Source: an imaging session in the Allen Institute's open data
# Inhibitory cells that quieten in front of a strong pattern

Inhibition in sensory cortex is expected to grow with the stimulus. In one column of one mouse's primary visual cortex, most inhibitory neurons did the reverse. They were busiest in front of a plain grey screen, and a high-contrast moving pattern turned down 82% of them, with a majority suppressed at every depth imaged. Only 13%, mostly deep, were turned up.

The obvious explanation is that the few inhibit the many. The timing allows it: slow and fast patterns each excite their own set of cells, which rise before the majority falls. But the amounts match poorly, since fast patterns suppress the majority twice as deeply while exciting the minority as a whole half as much. With nothing on the screen, the two groups rise and fall together.

## The circuit and the experiment

Other work divides cortical inhibitory neurons into a few families. Parvalbumin (PV) cells largely track the activity of nearby excitatory cells. Somatostatin (SST) cells inhibit most other cell classes, including the other inhibitory families. VIP cells mainly inhibit SST cells (reviewed in Dipoppa et al., 2018, Neuron). Large, strong gratings are known to excite SST cells and suppress VIP cells (Millman et al., 2020, eLife). In a survey that identified cells by their gene expression, gratings suppressed the small Sncg family but predominantly excited the others (Bugeon et al., 2022, Nature).

Here the calcium indicator jGCaMP8s was targeted to all inhibitory families, with nothing to tell them apart. Eight planes, each 400 µm wide, were imaged about 9.5 times a second. The four upper planes lay at nominal depths of 36–132 µm, in layer 1 and upper layer 2/3. The four lower planes lay at 226–354 µm, reaching approximately to layer 4. Counting cells seen in two planes only once, the column held 581 neurons. Activity is given as percentage change from baseline fluorescence (ΔF/F).

The mouse, a 110-day-old male, belonged to a learning study but had no task in this session. It ran on a disc for 42% of the hour and watched 1,093 drifting gratings, which are moving patterns of stripes. Each lasted two seconds, moved in one of eight directions and was followed by a second of grey. One block varied contrast from 5% to 80% at a slow drift of one cycle per second (1 Hz). Another varied drift rate from 1 to 15 Hz at 80% contrast. Both blocks were shown again after six minutes of grey. The logged stimulus times ran 20 seconds early, which all timings here allow for, and direction names assume the Allen Institute's usual convention.

## Strong gratings suppress four inhibitory cells in five

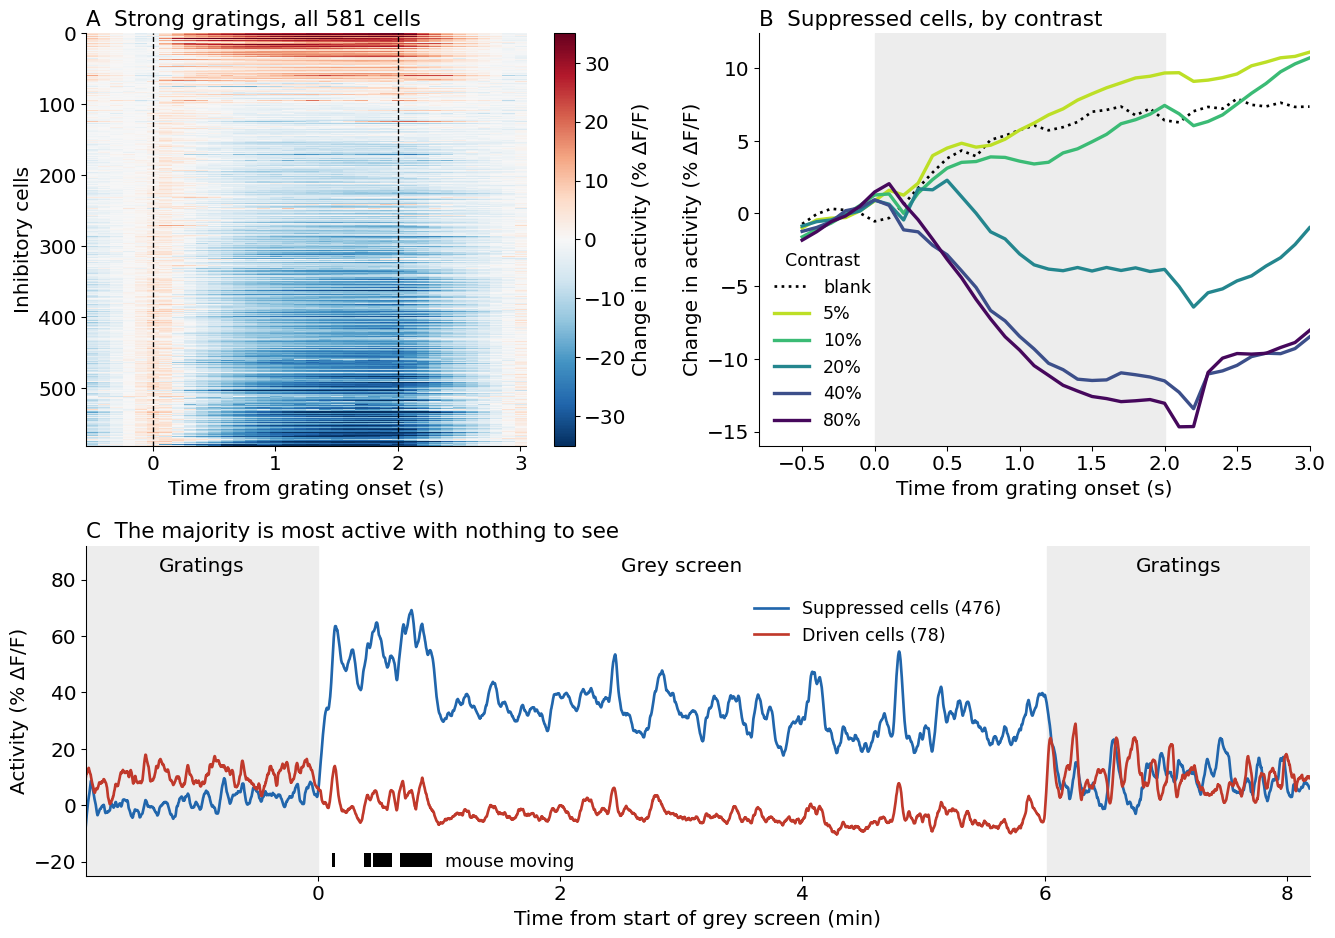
Over the 654 presentations at 80% contrast, 476 cells reliably fell and 78 reliably rose, each group by about 12% ΔF/F. I call these the suppressed and the driven cells. (Panel A shows the second half of the session, with cells ordered by their responses in the first.) Suppressed cells made up 91% of the upper planes and 74% of the lower. The labels describe an average over drift rates: 67% of cells were suppressed at 1 Hz and 83% at 8–15 Hz. Even counting excitation at any single rate, only 21% were excited.

Suppression set in between 10% and 20% contrast and was nearly complete at 40% (panel B). At 5% contrast the suppressed cells rose by 7% ΔF/F, which looks like a preference for faint patterns. But they rose by 6% on the 13 occasions in those blocks when a grating was left out. As a group they were mostly just recovering from the previous stimulus.

Their activity on grey was sustained (panel C). With the mouse still, they averaged 32% ΔF/F during the long grey period, against 1% and 9% during the gratings just before and after. They were still at 30% in the sixth minute. The one-second gaps between gratings therefore never show these cells at rest.

Movement does not explain the suppression, since 488 cells were suppressed with the mouse still and 456 while it ran. Nor does a bias towards bright cells, since 81% of the dimmest third were suppressed. The neuropil, the surrounding mesh of inhibitory axons and dendrites, also dimmed during gratings. However, the suppressed cell bodies typically dimmed 1.8 times as much, and 74% of all cells remained suppressed with the neuropil signal subtracted in full.

Known suppressed types, such as VIP and Sncg cells, are too scarce to account for three quarters of the lower planes. PV cells are probably among the suppressed. One possible mechanism is that a large grating lowers the activity of the whole local network. Mouse visual cortex behaves as an inhibition-stabilized network, in which inhibitory cells depend so heavily on local excitation that the two can fall together (Sanzeni et al., 2020, eLife). Excitatory cells were not recorded here, so this remains an inference.

## The driven minority lies deep and divides by speed

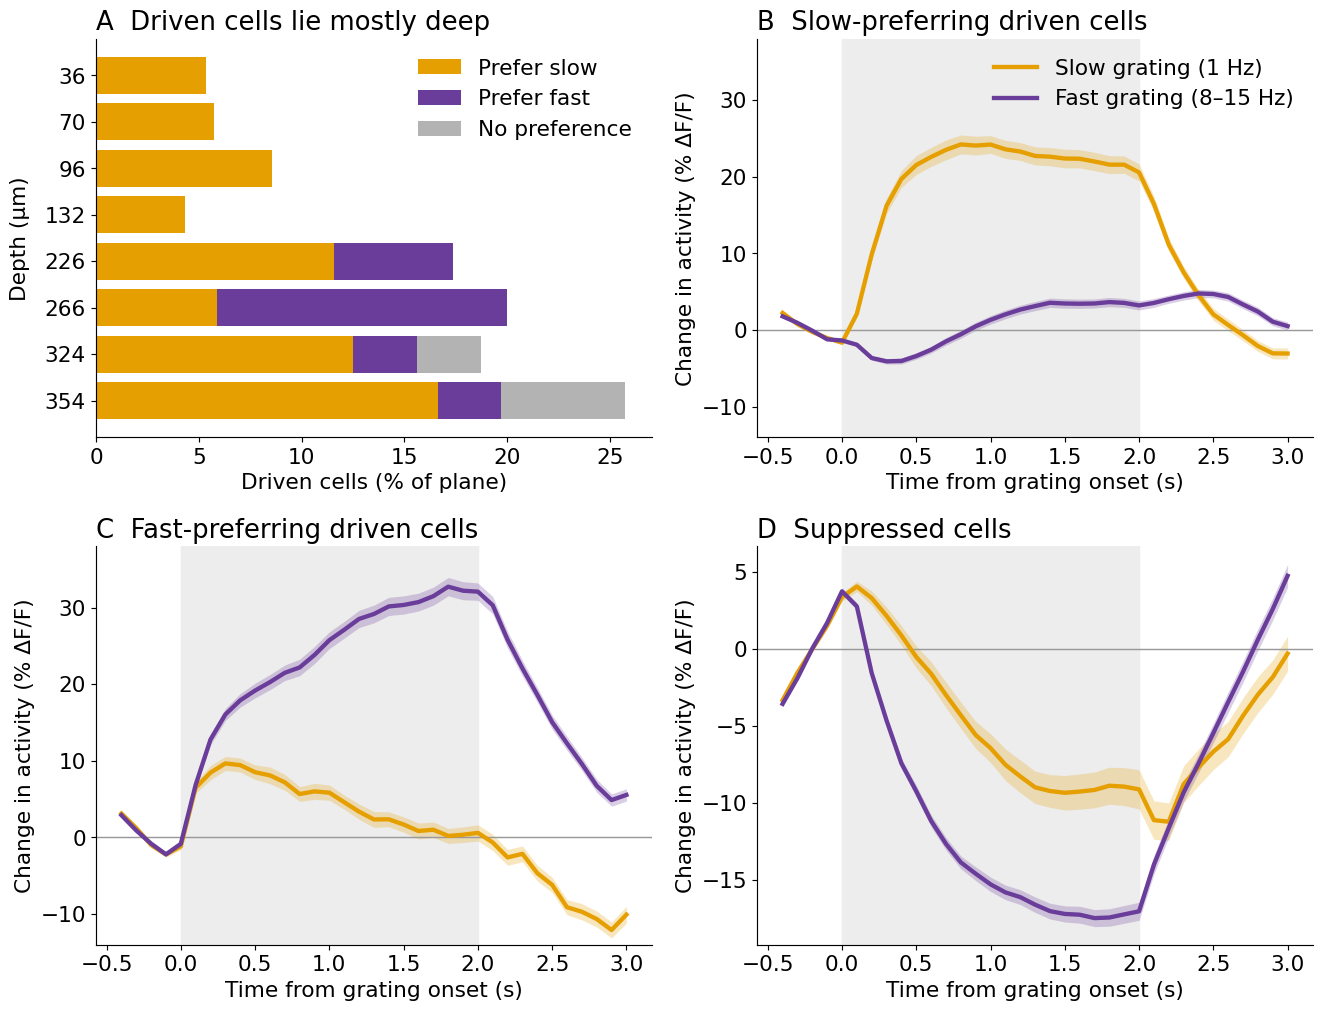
Driven cells were 15 of 268 in the upper planes (6%) and 63 of 313 in the lower planes (20%). Their response grew steadily with contrast, reaching 18% ΔF/F at the highest. On the long grey screen they sank to about 14 percentage points below their level during gratings.

All 15 upper driven cells preferred slow drift to fast. The lower ones were divided: 36 preferred 1 Hz, 21 preferred 8–15 Hz and six had no clear preference. Sixteen of the 21 fast-preferring cells lay at 226 or 266 µm (panel A). The segregation is not absolute, because five upper cells outside the driven group were also excited by fast gratings.

The size of this minority is less certain than that of the majority, because removing a falling neuropil signal can make a flat cell seem to rise. Forty-three of the 78 rose even in uncorrected fluorescence, against the dimming around them, and 33 of those were deep. Only nine of the fast-preferring cells kept their preference with the neuropil left in.

A response that grows with the contrast of a large grating, in cells concentrated at depth, matches published SST cells (Millman et al., 2020). My guess is that many driven cells are SST cells, and that the fast-preferring ones are a separate type or receive a different input.

## Each speed has its own early responders

If driven cells cause the suppression, they should respond first, and more drive should bring more suppression. At 1 Hz the order was right. Slow-preferring cells rose by 23% ΔF/F and reached half of their final response in 0.20 s (panel B above). Suppressed cells reached half of their fall in 0.73 s (panel D).

At 8–15 Hz the other set took over. Slow-preferring cells dipped and then crept up, averaging only 2%. Fast-preferring cells, which averaged 4% for slow gratings, now rose by 27% and reached halfway in 0.27 s (panel C). Suppressed cells followed at 0.40 s. The fast-preferring cells led in both halves of the session, both during running and at rest, and with the neuropil subtracted in full. Calcium signals fall more slowly than they rise, however, so such a lead is weak evidence of cause.

The second expectation failed. From slow to fast, the average response of all driven cells shrank from 17% to 9% ΔF/F, while suppression doubled from 7% to 15%. Of the 476 suppressed cells, 373 were significantly less active during fast gratings than slow ones, and only 24 were more active.

The summed activity of the driven cells therefore cannot alone set the depth of suppression. Either the few fast-preferring cells are unusually potent, or fast gratings engage a second route. That could be a withdrawal of excitation arriving from the thalamus or layer 4, or inhibition from cells below the imaged volume.

## Recovery is weaker after slow gratings

The two speeds also left different aftermaths. When a 4–15 Hz grating vanished, the suppressed cells rebounded at once and had gained 6% ΔF/F within 0.2 s. When a 1 Hz grating vanished, they first dropped by a further 2% (the notch in panel D above). The group fell at that moment on 78% of slow trials and on 7% of faster ones. The notch recurred in the contrast blocks, even at 10% contrast, which itself caused little suppression. It belongs largely to the surrounding inhibitory mesh: the neuropil dipped almost as much as the cell bodies, and subtracting it in full left only 0.6%.

Over the following second, the cells regained 20 percentage points after the faster gratings and only 7 after slow ones. They thus ended higher after the stimuli that had pushed them lower, 23% against 18% ΔF/F, and this crossing survived full neuropil subtraction. Simple relaxation towards a resting level would not produce it.

Lingering activity in the driven cells does not explain it either, because they shut off sooner after slow gratings than after fast ones. My guess is that the cause lies earlier in the visual pathway. A slow grating may dwell long enough to adapt each patch of retina, so that its removal acts as a new pattern, a brief negative afterimage. A fast grating would average out to grey and leave none.

## The two groups favour different axes of motion

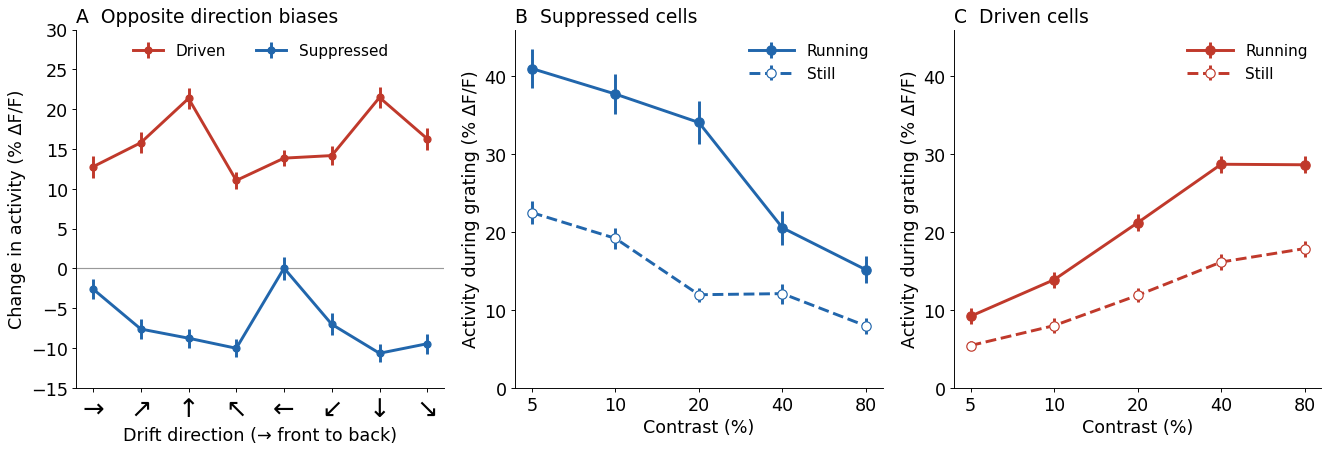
For slow gratings of at least 20% contrast, direction mattered greatly (panel A). Gratings moving up or down lowered the suppressed cells by 10% ΔF/F, whereas gratings moving forwards or backwards lowered them by only 1%. Fully 92% of suppressed cells were more active during horizontal motion. Driven cells leaned the other way, rising by 21% for vertical motion and 13% for horizontal, and 82% of them shared that bias. Because opposite directions had similar effects, the relevant feature may be the orientation of the stripes.

The axis that most excites the minority thus most suppresses the majority, as direct inhibition would predict. But the match goes no further. Oblique gratings drove the minority about as much as horizontal motion did, yet suppressed almost as well as vertical. Across all eight directions, drive did not reliably predict suppression, so each group may inherit its bias from its own inputs. At 8–15 Hz the driven cells had no shared bias, and that of the suppressed cells was gone or slightly reversed.

Running does not explain the biases. When running, the mouse averaged about 12 cm/s during motion along either axis. Both biases also survived when it stood still, with suppression of 8% against 3% and drive of 17% against 10%. Two thirds of the driven cells kept their vertical bias in uncorrected fluorescence, although the neuropil around them favoured horizontal motion. Eye movements remain an untested rival, since eyes that follow slow horizontal drift would reduce motion on the retina.

One published result was not evident in the group average. VIP cells strongly prefer faint front-to-back motion (Millman et al., 2020), but the upper suppressed cells were equally active for faint motion in the two horizontal directions. A VIP preference may be diluted here among other families.

## Running lifts both groups

Running raised activity in 67% of cells and lowered it in 10%. It did not favour one group at the other's expense, but added most to whichever group the stimulus had left active (panels B and C). At 5–10% contrast, running took suppressed cells from 21% to 39% ΔF/F and driven cells from 7% to 12%. At 80% contrast, it took suppressed cells from 8% to 15% and driven cells from 18% to 29%.

Running therefore acted like a gain, steepening two contrast curves of opposite slope. A mechanical shift of the brain would not depend on contrast in this way. The result agrees with reports that locomotion raises VIP, SST and PV activity together during visual stimulation (Pakan et al., 2016, eLife). Neuromodulation linked to arousal is a likely cause, though running and arousal cannot be separated here.

The cells that running turned down were concentrated near the surface. They made up 32% of the shallowest plane and about 3% of the lower four. They may be a distinct layer 1 population, but small movements of the focal plane during running could also contribute.

## Without a stimulus, the groups move together

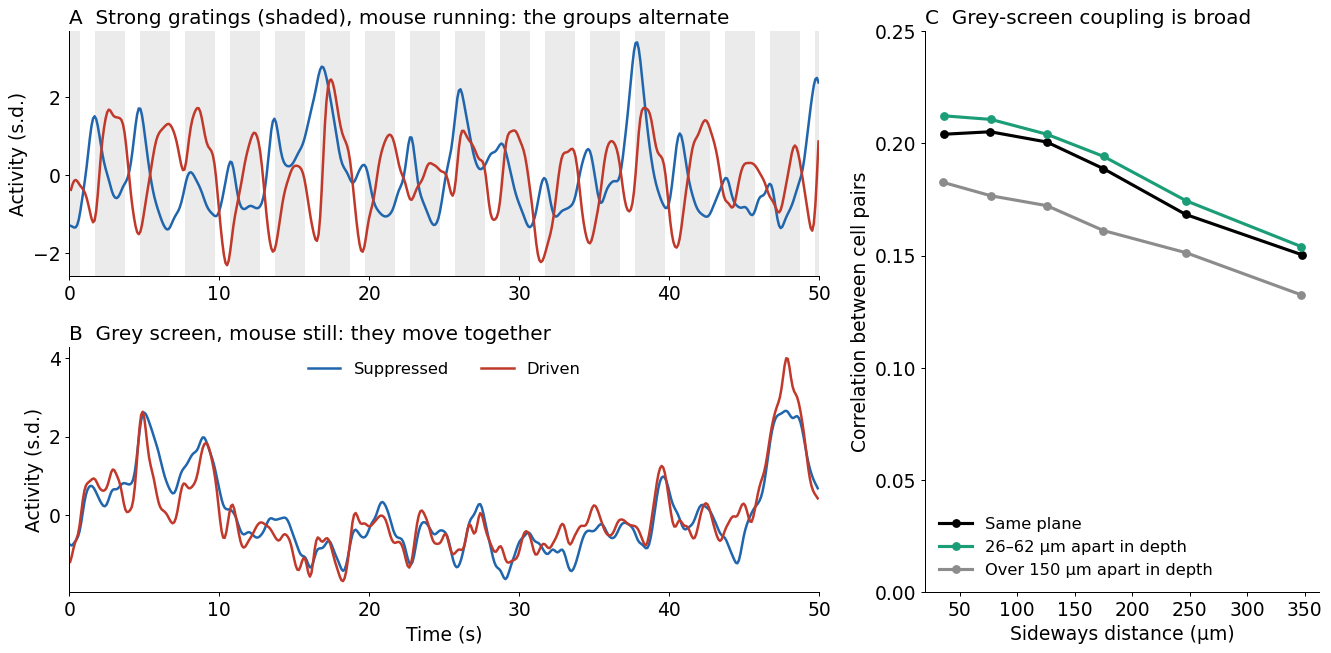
During strong gratings the groups took turns (panel A shows an excerpt). Their average time courses correlated at −0.97, largely because the groups were defined by opposite responses; moment to moment, over whole blocks, they were only weakly related. If mutual inhibition dominated their relationship, they should alternate spontaneously. Instead, over 280 s of grey screen with the mouse still, they rose and fell together (panel B). Their correlation was +0.77, where chance stayed within about ±0.18. Even during gratings, their trial-to-trial departures from the usual activity were positively correlated, at +0.46.

The strength of this agreement depends on the neuropil. Full subtraction lowered the grey-screen value to about +0.4, and to about +0.2 for the 43 most securely driven cells. In neither case did it become negative.

The shared fluctuation was spatially broad (panel C). Pairs of cells in one plane correlated at 0.20 when less than 50 µm apart and at 0.15 when more than 300 µm apart, or 0.12 and 0.09 with full neuropil subtraction. Pairs in neighbouring planes were just as correlated, which argues against light spilling between adjacent cells. Coupling was stronger within upper planes, at 0.20–0.24, than within lower planes, at 0.12–0.16, although poorer signal at depth may contribute. Similarity of stimulus preference did not decline with sideways distance at all.

Pairs that fluctuated together on grey also tended to share trial-to-trial fluctuations during gratings, with a correlation across pairs of 0.45. Grey-screen coupling was a weaker guide to shared stimulus preference, at 0.18. The simplest reading is that a common input, perhaps arousal or local excitation, moves the whole column, while visual input pulls the two groups apart on top of it.

## Each cell keeps its role

The two halves of the session were 34 minutes apart, and the mouse ran more in the second. Of 549 cells with a reliable response in the first half, 98% responded with the same sign in the second. Response sizes correlated at 0.92 across cells. Among the driven cells, 77 of 78 leaned towards the same speed in both halves.

Direction preferences were stable and also individual. Allowing for running and preceding activity, a cell's tuning curve for slow gratings matched its own later curve with a median correlation of 0.77, against 0.31 for another cell's. Its preferred axis typically moved by only 10°. Activity patterns from one half identified which of eight directions was shown in the other on 70% of trials, where chance is 12.5%. The suppressed cells alone achieved 57%, and the much smaller driven group 68%. Suppression is thus not a featureless shutdown. Each cell probably draws on a fixed, slightly biased set of inputs that shapes how far it falls.

## What this column suggests

In this mouse, a strong pattern shifted inhibitory activity from a widespread, continuously active majority to a small and mostly deep minority, whose active members depended on speed. Direct inhibition of the many by the few fits the order of events, but the summed activity of the few does not predict how far the many fall.

The 82% should not be taken as a general figure for visual cortex. Receptive fields were not mapped, and a column looking near the edge of the screen could receive more suppression than drive. Calcium signals also miss brief bursts and may under-report fast-spiking cells. One guess is testable: if SST cells are the slow-preferring set and inhibit the majority, silencing them should weaken suppression by slow gratings far more than suppression by fast ones.

